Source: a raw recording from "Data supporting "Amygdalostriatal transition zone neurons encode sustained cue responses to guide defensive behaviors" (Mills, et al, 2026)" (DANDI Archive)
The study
The amygdalostriatal transition zone (ASt) lies between the amygdala and the tail of the striatum and contains neurons expressing Drd1a or Drd2. The authors imaged calcium in either population in freely moving mice hearing reward and shock tones, or in contextual fear conditioning, to ask how these neurons represent threat and reward cues and how this relates to defensive behaviour.

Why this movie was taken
It is one recording of many, imaged trial 20 of 30, not chosen for its content. Male Drd2-Cre mouse J917 is an unpaired control: tones do not predict reward or shock. One-photon head-mounted Miniscope; unnamed calcium indicator in Drd2-expressing ASt neurons, brighter when active. Left: fluorescence, mostly out-of-focus glow. Right: change from each pixel's baseline (30th percentile of this clip), smoothed, diffuse background subtracted; active cells are bright spots, paired light and dark edges residual motion. The clip runs 0 to 27.87 s, 139 frames, about 0.2 s apart (3 raw frames averaged each). The tone, control counterpart of the shock tone, starts at 8.8 s (nominally 10 s). Shocks or rewards are not logged; no reward-port entry was detected. Authors' motion correction; no bleaching correction stated; cropped to the lens, scale not recorded, possibly rotated or mirrored.

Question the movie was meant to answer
Does activity of individual Drd2 neurons change around a tone that predicts no outcome, and if so, which cells and when?

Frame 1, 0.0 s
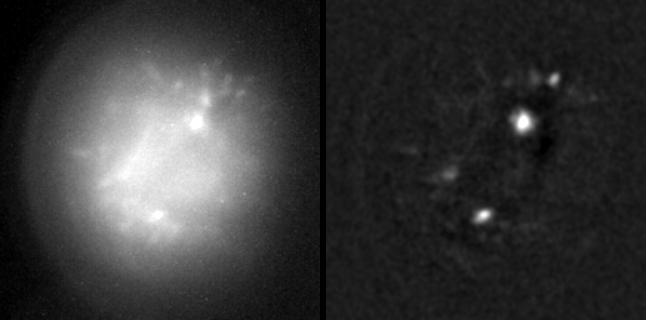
The Drd2 neurons of the amygdalostriatal zone are already active, sparsely and without any tone, which is 8.8 s away. Most are probably indirect-pathway-type spiny projection neurons, though in striatum Drd2 is also expressed by cholinergic interneurons. Elsewhere in striatum, spiny neurons rest at hyperpolarised potentials and need strong excitatory input, mainly from cortex and thalamus, to reach spike threshold, and individually they respond unreliably (PMC11057506); dopamine acting on D2 receptors tends to lower their excitability. Spikes open voltage-gated calcium channels, and the indicator reports the calcium that enters, outlasting the spikes themselves.

Two cells stand far above their baselines: a strongly bright one beside a cluster of small bright structures, and an elongated one across the field. A smaller cell in that cluster is moderately active, and a fainter, blurred source, perhaps deeper, lies to one side of the line joining the two bright cells. Both strong cells also stand out in the raw fluorescence, so they are not products of the subtraction. The rest of the field is quiet or out of focus; silence here cannot show that cells are absent.

This activity probably reflects ongoing behaviour or internal state. The test is whether the same cells, or new ones, change at a tone that 19 earlier trials have left without a predicted outcome.

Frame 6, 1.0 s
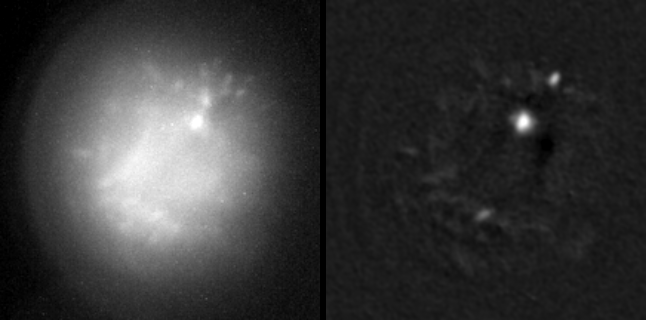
Two of the active Drd2 neurons are falling back toward baseline while two stay active, so these cells are not switching off as one group. The elongated cell dims steadily across the second to a faint remnant and is no longer distinct in the raw fluorescence. The blurred cell almost vanishes.

The elongated cell's smooth decline without a rebound, with a time constant of about 0.9 s, suggests that firing had stopped or dropped sharply. Calcium is then probably pumped out of the cell and into internal stores while the indicator releases what it had bound, so the spikes may have ended before the clip began.

The brightest cell and the small cell in the cluster barely change, which suggests continued firing, though saturation at the bright cell's centre could hide a slow fall. The dark patch beside it deepens, but background subtraction or motion could cause this, so it is not evidence of inhibition. With the tone still 7.8 s away, these declines are spontaneous with respect to it.

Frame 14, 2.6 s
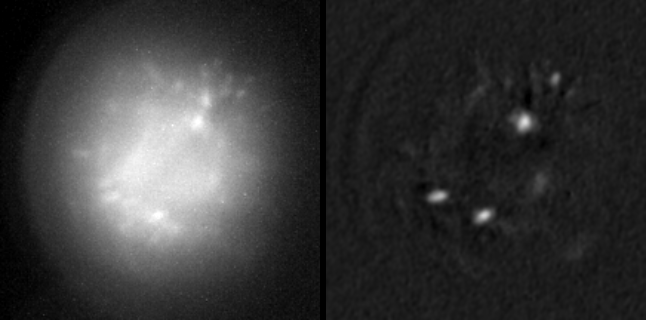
Drd2 neurons fire in turn rather than together, still 6.2 s before the tone. A previously quiet cell, close to the elongated one, starts to brighten at 1.2 s and is strongly active by 1.6 s, then dims partly. The elongated cell finishes its decline to near baseline by about 2.0 s and then reactivates abruptly between 2.0 and 2.6 s. Both are also distinct in the raw fluorescence. The fast rises and slower falls fit brief bursts of spikes admitting calcium that then takes longer to clear. The roughly one-second stagger suggests that each cell receives its own effective input, although a shared behavioural sequence could recruit them in order.

The brightest cell and the small cluster cell now fade gradually, which weakens the earlier suggestion of continued firing: slowly clearing calcium or a reduced rate would fit too. A faint blurred glow also appears beyond the brightest cell, probably from a deeper, out-of-focus source. Such spontaneous reactivation means that a single rise after the tone would not prove a response to it.

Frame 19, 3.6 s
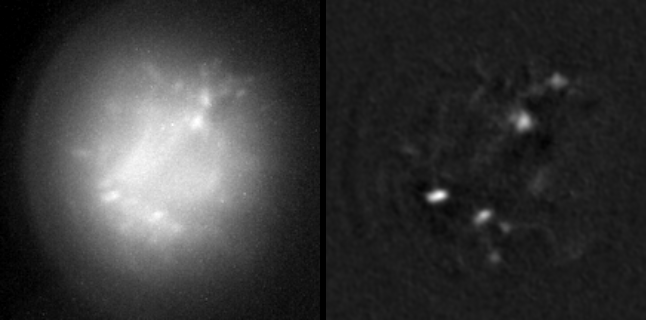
Two neighbouring Drd2 neurons, the elongated cell and its close neighbour, now rise together, qualifying the earlier picture of cells firing only in turn. Both brighten from 2.6 to 2.8 s. The one farther from the newly active cells reaches its strongest level around 3.0 s and stays high, whereas its partner fades from 3.2 s. Probably both received a further burst of spikes, perhaps from shared excitatory input, and firing outlasted it in one cell. Saturation could also prolong the apparent plateau.

Near the fading partner, a small faint source appears at 3.0 s and another from 3.2 s, probably weakly active or deeper neurons. The thin arc extending from the first could be a neurite or motion. The brightest cell keeps fading slowly, without a clear new burst. In the cluster, a second cell starts to brighten from about 3.4 s, right beside the small cell that has been fading since the start. Together they look like one broader spot at 3.6 s. The tissue moves far less than the distance between them, so recruitment of a neighbour is more likely than motion. Even partly coordinated activity therefore arises 5.2 s before the tone.

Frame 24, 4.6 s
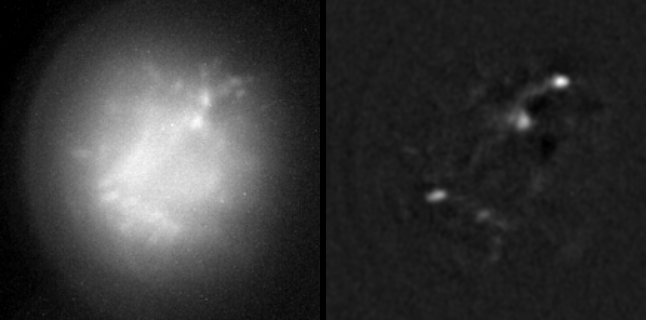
Activity passes from one group of Drd2 neurons to another, still 4.2 s before the tone. The pair that rose together now declines smoothly. The longer-lasting cell leaves its plateau and dims, its partner falls to a faint remnant, and the two small sources beside it almost vanish. Firing has probably stopped or slowed in all of them, leaving calcium to clear.

Meanwhile the newly recruited cell in the cluster brightens steadily and becomes the strongest source by 4.6 s. It outshines the small cell beside it that was active at the start of the clip, so within the cluster too activity has moved from one neuron to the next. Its climb over about a second, slower than the earlier abrupt rises, would fit continued spiking that adds calcium faster than it is cleared.

A thin band from this cell toward the formerly brightest one also strengthens, perhaps a calcium-filled dendrite, but the deepening dark patch alongside leaves motion or background subtraction possible. The formerly brightest cell fades only slowly, so even neighbours behave differently.

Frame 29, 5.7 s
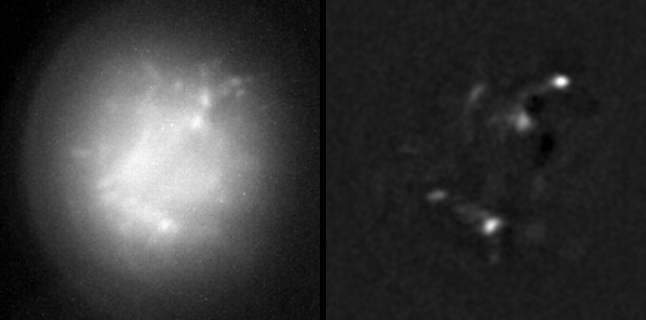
Another Drd2 neuron is recruited, 3.1 s before the tone. It lies right beside the faded partner of the earlier pair. It begins to brighten at about 5.1 to 5.3 s and is strong by 5.5 to 5.7 s, and it also emerges in the raw fluorescence. This abrupt rise probably reflects a burst of spikes. The small weak source that appeared nearby at 3.0 s lies more than a cell's width away, so this is probably a different neuron. The pair's longer-lasting member keeps dimming through the onset, so the new burst does not re-engage it.

A faint band from the new cell toward that fading cell could be a calcium-filled dendrite or blurred neighbours. The recruited cluster cell stays bright, which fits continued firing, though saturation may hide a change, while the band leading from it weakens. Beyond the slowly dimming, formerly brightest cell, a thin streak strengthens gradually from about 5.0 s. It may be a neurite, but its shape and the deepening dark patches leave motion possible.

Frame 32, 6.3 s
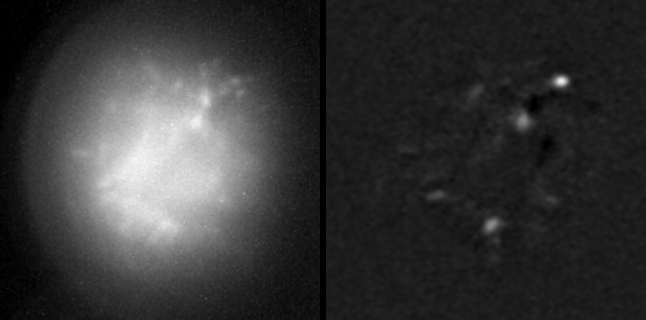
The newly recruited Drd2 neuron's burst has already ended or slowed sharply: it dims to roughly half its strength between 5.7 and 6.3 s, smoothly and without a second rise. Its calcium is probably being cleared with few new spikes to replace it.

The faint band beside it goes first, nearly lost by 6.1 s. Thin dendrites, with more membrane for their volume, generally clear calcium faster than cell bodies, so this fits a dendrite of that cell, though a weak, blurred neighbour could look the same. The pair's longer-lasting cell keeps fading, and so does the streak beyond the formerly brightest cell; its rise and fall in place slightly favour a calcium transient over motion.

The recruited cluster cell is still the strongest but has begun to dim from about 5.9 s, so its firing has probably slowed, and the formerly brightest cell goes on fading slowly. A faint, thin source appears at 6.3 s across from the fading burst cell, possibly the start of a rise, though still too weak to be sure. With the tone 2.5 s away, activity is narrowing toward a few slowly fading cells.

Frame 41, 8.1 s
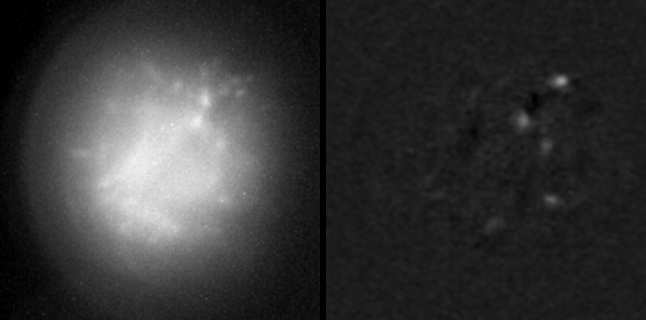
Another Drd2 neuron fires 2 to 2.5 s before the tone. The faint source across from the fading burst cell at 6.3 s was its onset. It brightens sharply by 6.5 s, peaks around 6.9 s, also emerges in the raw fluorescence, and then fades smoothly to 8.1 s, as expected if a short burst admitted calcium that is now being cleared.

Between this cell and the formerly brightest one, a weaker source appears by about 7.3 s and persists, becoming more compact and slowly stronger. A small spot in the raw fluorescence supports a modestly active neuron, but it arises where a dark patch had been, so residual motion may contribute.

The earlier burst cell falls almost to baseline, and the pair's longer-lasting cell nearly disappears. The recruited cluster cell keeps dimming, to about half its peak, while remaining the strongest. Its decline, with a time constant near 3 s, is slower than that of the brief bursts, so a little firing may continue. The population thus approaches the tone, 0.7 s away, with residual calcium still falling in several cells and one cell gently rising, a moving baseline for judging any response.

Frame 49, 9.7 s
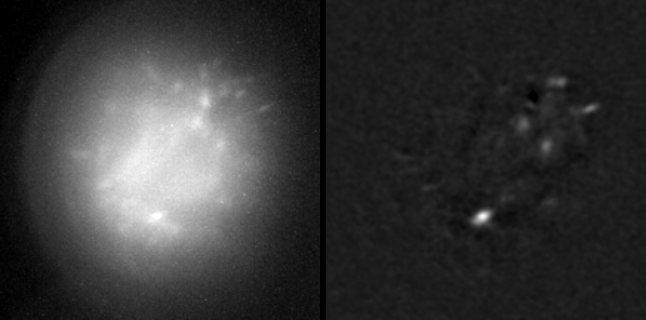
The elongated Drd2 neuron fires again just after the tone starts at 8.8 s, and a thin source joins it, while most other cells continue their earlier declines. The thin source, beyond the cluster, appears faintly at 9.1 s and strengthens through 9.7 s. The elongated cell jumps from near baseline at 9.1 s to strong by 9.5 s and still brighter at 9.7 s, probably a burst of spikes. Its position, allowing for a slight tissue drift, is that of the cell active at 0.0 s and again at 2.0 to 3.0 s, so this is its third episode. Both sources emerge in the raw fluorescence, though the thin one could be a neurite.

Auditory input could recruit them at this delay, but so could arousal or chance, since the same elongated cell burst before any tone. A slow tissue shift also begins now, but by much less than a cell's width.

Not all changes follow the tone. A second lobe lights abruptly in the cluster at about 8.4 s, in the raw fluorescence too, probably a neighbour firing as the larger cell dims. The weaker cell that appeared by 7.3 s goes on strengthening straight through tone onset, and another weak source appears by 8.7 s and soon fades. The response, if it is one, is sparse.

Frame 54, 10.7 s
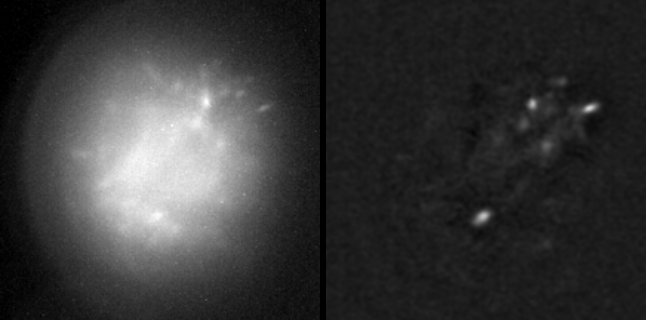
The Drd2 neurons active since the tone began now diverge, and another source joins them about 1.7 s after tone onset. The elongated cell stays near its peak until about 10.1 s, then dims steadily to 10.7 s. Its spiking probably slowed or stopped, so it behaves like its own brief bursts before the tone and does not follow the continuing sound. The thin source keeps strengthening and becomes clearer in the raw fluorescence, which suggests ongoing calcium entry, though it could still be a neurite.

The new compact source emerges within the cluster by 10.5 s and is stronger by 10.7 s, when the bright structure there also brightens in the raw fluorescence. A burst of spikes is likely, but the dark patch beside it vanishes at the same moment, so a small tissue shift may contribute. The two-lobed cluster signal fades, while the weaker cell that began before the tone has stopped rising. Such staggered onsets argue against one synchronous tone response, without excluding delayed, cell-specific effects.

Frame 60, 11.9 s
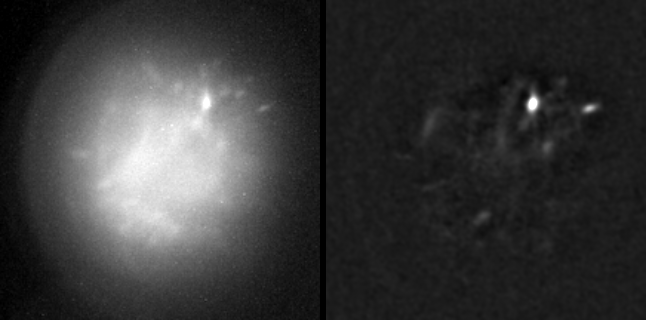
The compact Drd2 neuron within the cluster is now strongly recruited and dominates the population 3.1 s into the trial's tone period. It brightens step by step from 10.7 to 11.9 s at a fixed position, and its structure brightens in the raw fluorescence too, which makes a tissue shift an unlikely main cause. This climb of more than a second fits sustained or repeated spiking that adds calcium faster than it is cleared, although saturation hides its latest size. Its climb also coincides with the mouse's fastest movement of the tone period, so movement-related input is as plausible as a delayed auditory effect. A short projection from the cell may be a proximal dendrite; the darkening around it is probably background subtraction, not inhibition of neighbours.

The elongated cell meanwhile decays smoothly to a faint remnant, as calcium clears without renewed firing. The thin source peaks at about 10.9 s and then begins to dim slowly, so calcium entry no longer keeps up with removal. A faint, blurred band strengthens on the far side of the field, but motion could produce it. Activity thus passes between cells, as it did before the tone.

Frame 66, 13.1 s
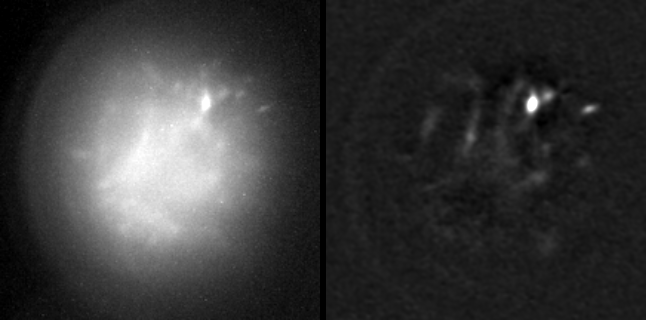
The compact Drd2 neuron stays strongly active 4.3 s after tone onset, and a second source right beside it now joins. This neighbour is a faint extension at 12.7 s and a distinct spot by 12.9 to 13.1 s. It also strengthens in the raw fluorescence, so a burst of spikes is likely, although scattered light from the brilliant cell or a small shift could add to it. Its late onset, while the compact cell is already at a plateau that saturation may exaggerate, suggests separate timing rather than a shared tone-locked input.

The elongated cell reaches baseline by about 12.5 to 12.9 s, completing its calcium clearance, while the thin source keeps dimming slowly. An elongated band in the middle of the field grows from 12.1 to about 12.9 s, with a brighter bead along it, as the far-side band fades. The bead could be a deep neuron with a dendrite, but a shifting vessel or tissue edge is as plausible. A blurred source below the cluster at 13.1 s is too new to interpret.

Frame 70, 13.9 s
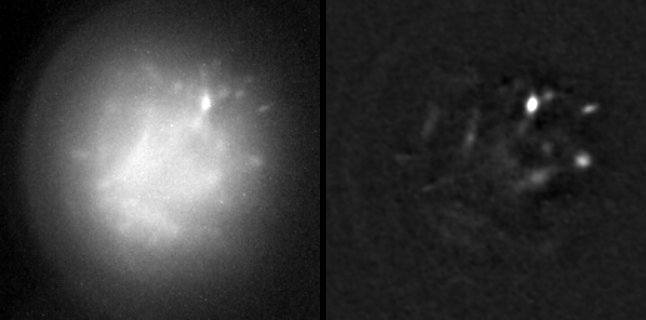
Another Drd2 neuron is recruited about 4.5 s after tone onset, while the cell beside the compact neuron is already falling silent. The new cell, on the far side of the field's centre from the bands and below the thin source, is barely detectable at 13.1 s. It then brightens at every step to 13.9 s as a round, fixed spot that also emerges in the raw fluorescence. A climb of 0.8 s without a pause suggests continued spiking, with calcium entering faster than it is removed.

The compact cell's neighbour dims from about 13.3 s while the compact cell stays bright. This separate time course weakens scattered light as an explanation and fits a brief burst followed by clearance, although saturation could hide a fall in the compact cell.

The blurred source below the cluster strengthens until about 13.5 s, then eases. It is probably a deeper neuron with a process, but motion remains possible. The thin source continues its slow decline and the middle band fades. Recruitment remains staggered, not locked to tone onset.

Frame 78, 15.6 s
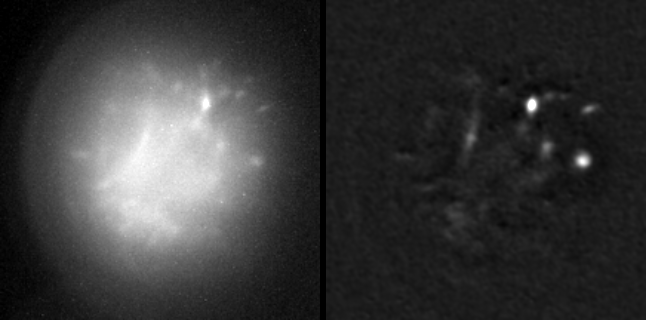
The most recently recruited Drd2 neuron reaches its peak, and a weaker one fires again 5 to 6 s after tone onset. The first brightens for about 2 s in all, until roughly 15.1 s, and has begun to dim by 15.6 s, a round, fixed spot throughout. Its spikes therefore probably went on for most of that climb and then slowed. The weaker source, between it and the compact cell, is the cell that first appeared before the tone at 7.3 s and had faded by 13.7 s. It recovers to moderate strength by 14.9 s and emerges in the raw fluorescence, so modest renewed firing in a slightly deeper cell is likely.

Other sources decline: the blurred source below the cluster almost disappears, the thin source keeps dimming slowly, and the compact cell's saturated core shrinks, revealing a probable slow fall.

The middle band returns from 14.9 s along a raw-image edge that also sharpens, favouring tissue or focus movement over a neuron. A broad glow peaking near 14.7 s could be deep activity or motion. Recruitment still follows no single tone-locked time.

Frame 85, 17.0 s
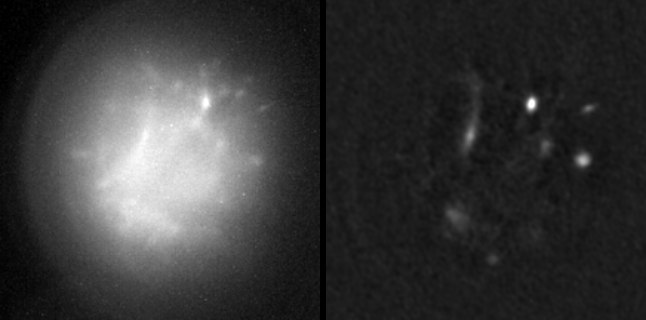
Most Drd2 neurons recruited during the tone are quieting, 7 to 8 s after its onset. The round cell dims smoothly past its peak, the weaker cell between it and the compact neuron fades too, and the thin source continues the slow decline it began near 11 s. Spiking has probably slowed or stopped in each, so calcium removal now outpaces entry. The compact cell also shrinks slowly and remains strongest. A shared loss of excitatory drive could explain this, but so could separate bursts that began and ended at different times, which their unequal onsets favour.

On the opposite side of the field, the broad glow of 14.7 s weakens until about 16.2 s and then gathers into a blurred source by 17.0 s, perhaps a deep neuron becoming active again. A small spot near it peaks at about 16.6 s and then weakens, suggesting a brief, weak burst. It lies where a small source was active at 3.6 s, so it is probably the same neuron.

The middle band and its bead strengthen while light-dark edges elsewhere subside. This weakens my motion reading and makes a neuron with a dendrite more plausible, although a slow focus shift or vessel edge remains possible.

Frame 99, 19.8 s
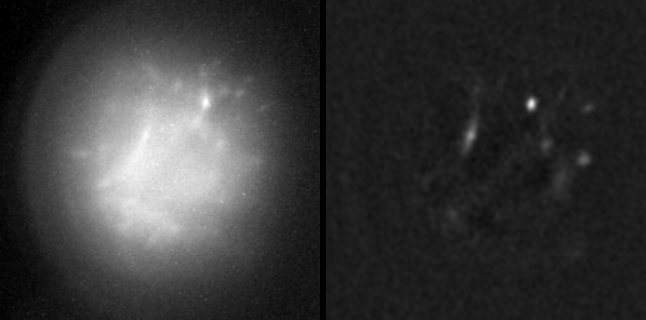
The Drd2 neurons recruited during the tone mostly keep quieting, and nothing changes abruptly around 18.8 s, when the tone should end if it lasted its nominal 10 s. The round cell dims smoothly to less than half its strength, the thin source fades to a remnant, and the compact cell dims by about a quarter but remains strongest. The round cell's decline, with a time constant near 3 s, is slower than the elongated cell's, about 1 s, so some spiking may continue as calcium is cleared, or it may have accumulated a larger calcium load.

The weaker cell between the round and compact cells brightens modestly until about 18.0 s before fading. Probably a few more spikes interrupted its decline.

The diffuse patch and its small neighbour disappear or nearly so, consistent with brief, weak activity. The middle band persists, still not clearly neuronal. A blurred glow emerges below the round cell from about 18.8 s; a deep neuron is possible, but the darkening beside it allows motion, so it is weak evidence for a tone-offset response.

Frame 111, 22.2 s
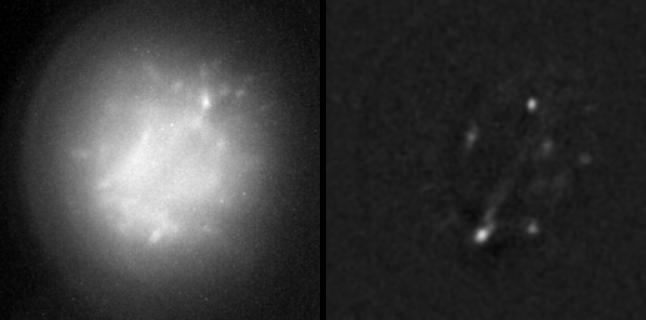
Drd2 neurons on the side of the field away from the cluster become active in quick succession, about 2.5 to 3.5 s after the tone's nominal end. A weak source appears by 21.4 s and dims by 21.8 s, as a second, compact one emerges nearby. By 22.2 s the second is fading, while a much stronger source has ignited right beside the first. Both later ones emerge in the raw fluorescence, so bursts of spikes are likely. The weak first source lies where the cell that burst at 5.7 s was, so it is probably that neuron firing less, and the strongest is its neighbour. The long band from the strongest cell could be a calcium-filled dendrite, though adjacent darkening allows motion. Their lateness and staggering make a simple tone-offset response unlikely.

The weaker cell between the round and compact cells strengthens again until about 21.0 to 21.4 s, then fades, suggesting another brief burst. The glow below the round cell peaks near 20.2 s and then fades. The round cell keeps clearing calcium, and the compact cell goes on dimming. The middle band fades in place, its ends before its bead; this fits dendrites clearing faster than a soma, but a focus change remains possible.

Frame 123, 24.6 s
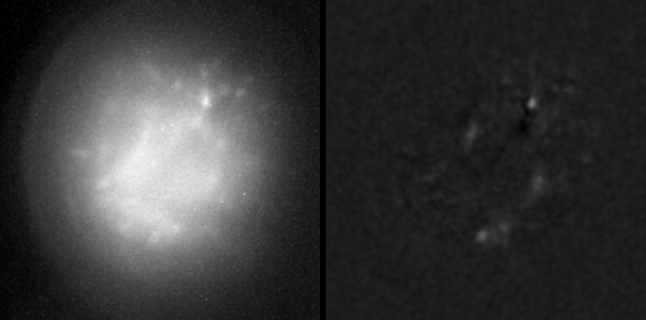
The strongest late Drd2 neuron fires only briefly: it peaks near 22.4 s, about 3.6 s after the tone's nominal end, then dims smoothly to a weak spot by 24.6 s, as expected if spiking stops and calcium is cleared. Its long band rises and peaks with the cell, then fades by 22.8 to 23.0 s while the cell is still more than half as bright. That order favours a dendrite with faster clearance, though a separate blurred process or motion could look similar.

The compact source nearby also fades to baseline. Meanwhile, a separate blurred source forms from about 22.4 s, about two cell widths from the glow that lay below the round cell and has now nearly gone. It peaks around 23.4 to 23.8 s and then weakens, close to where blurred sources rose near 2.6 and 13.5 s, which makes a deep, repeatedly active neuron more likely. A patchy source beside the strongest cell appears only at 24.2 s, too weak to call recruitment.

The round and weaker cells approach baseline, ending their tone-period activity. The compact cluster cell dims too, but the dark patches deepening beside it suggest motion contributes. Activity remains brief and staggered.

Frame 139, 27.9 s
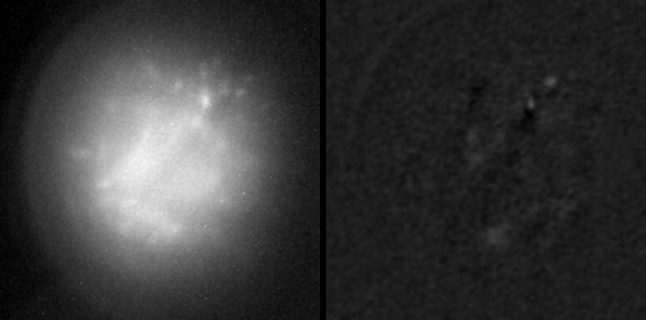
The Drd2 population ends the clip in a quiet phase, with weak, separate activity instead of a shared response. The elongated source in the middle of the field, probably the earlier band's bead, brightens from 24.6 s to a peak near 25.0 s and then fades to a diffuse remnant by 27.9 s. This second rise and fall in place favours an active neuron over a fixed vessel edge, though a focus change remains possible.

The strongest late cell finishes clearing its calcium, losing its compact spot by about 26.3 s. The patchy source beside it merges into a blurred glow that peaks near 26.7 s before weakening, perhaps a deeper neuron. The deep source below the round cell also fades, and the compact cluster cell continues its slow decline.

In the cluster, a small spot rises abruptly at about 27.5 s and stays up to the end, in the raw fluorescence as well. It lies where the second lobe lit at 8.4 s, so the same neuron has probably fired again, now long after the tone. Several cells changed during the tone, but comparable bursts preceded and followed it; this single trial cannot separate tone responses from spontaneous activity.

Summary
Drd2 neurons of the amygdalostriatal zone show sparse, staggered activity, with little evidence of the whole population acting together. Each rise probably reflects spikes admitting calcium, and each fall its clearance or slowing spikes; saturation and glow limit finer reading. Most are probably spiny neurons, which elsewhere in striatum need strong excitatory input to fire.

Before the tone, two strong cells are active at 0.0 s. Others rise at 1.2–1.6, 2.0–2.8, 5.1–5.7 and 6.3–6.9 s, mostly as brief bursts. In the cluster, the small cell active at the start gives way to a neighbour recruited from 3.4 s, which fades slowly from about 5.9 s, and another lobe lights at 8.4 s.

After tone onset at 8.8 s, the elongated cell bursts by 9.5 s and a thin source strengthens to 10.9 s, then slowly dims. The compact cluster neuron starts by 10.5 s, dominates by 11.9 s and declines slowly. The round cell climbs from 13.1 s, peaks near 15.1 s, then fades over several seconds. After the tone's nominal end at 18.8 s, cells burst at 21.4–22.4 s. By 27.9 s, activity is weak, though one cluster cell has just risen at 27.5 s.

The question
The movie answers this partly. Individual Drd2 neurons clearly change around the tone: the elongated cell and thin source at 9.1–9.7 s, the compact cell at 10.5–11.9 s and the round cell at 13.1–13.9 s. It does not show that the tone caused these changes. Onsets spread over more than 4 s, and similar bursts occur beforehand (5.1–5.7, 6.3–6.9 and 8.4 s) and afterward (22.0–22.4 s). The elongated cell had already been active at 0.0 s and 2.0–3.0 s, so its post-onset burst is not unique to the tone. Tracked body speed does not settle the cause: the mouse was still in the first 2.8 s and around 22 s, when cells burst anyway, yet the compact cell's climb coincides with faster movement. In neighbouring ventral tail striatum, about 8% of indirect-pathway neurons responded to tones during conditioning and about 16% to movement onset without tones at habituation (PMC9897731). A never-reinforced tone evoked no average response in tail striatum, but a tone explicitly unpaired from shock did (PMC12139847), so an unpaired tone is not necessarily meaningless. One trial cannot separate auditory response, movement and chance.

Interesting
1. Decay times differ and appear typical of the cell. The elongated cell fades with a time constant of 0.9–1.1 s after each of three episodes, the round cell and the cluster neighbour near 3 s, and the thin source and compact cell near 6 s. The compact cell's immediate neighbour fades in under 2 s, so location alone does not explain it. Continued firing, calcium load, indicator level or Drd2 cell type could. The difference is clear, its cause unknown; paired electrical recording and cell-type markers would test it.

2. Several cells return. The elongated cell fires three times, the weaker cell between round and compact cells rises near 7.3, 14.9, 17.8 and 21.0 s, and a cluster lobe lights at 8.4 and 27.5 s. Recurrence that ignores the tone suggests ongoing state or behaviour. I have moderate confidence in the identities, low in the cause; tracking cells across all 30 trials with video, against shuffled tone times, would test it.

3. Bands beside two burst cells fade before their presumed somata (5.7–6.3 and 22.4–23.0 s), as do the ends of the middle band before its bead (by 22.2 s). Faster dendritic clearance is plausible, with low to moderate confidence because motion, background subtraction and focus changes remain possible. Two-photon imaging with sparse labelling and a static reference marker could test it.

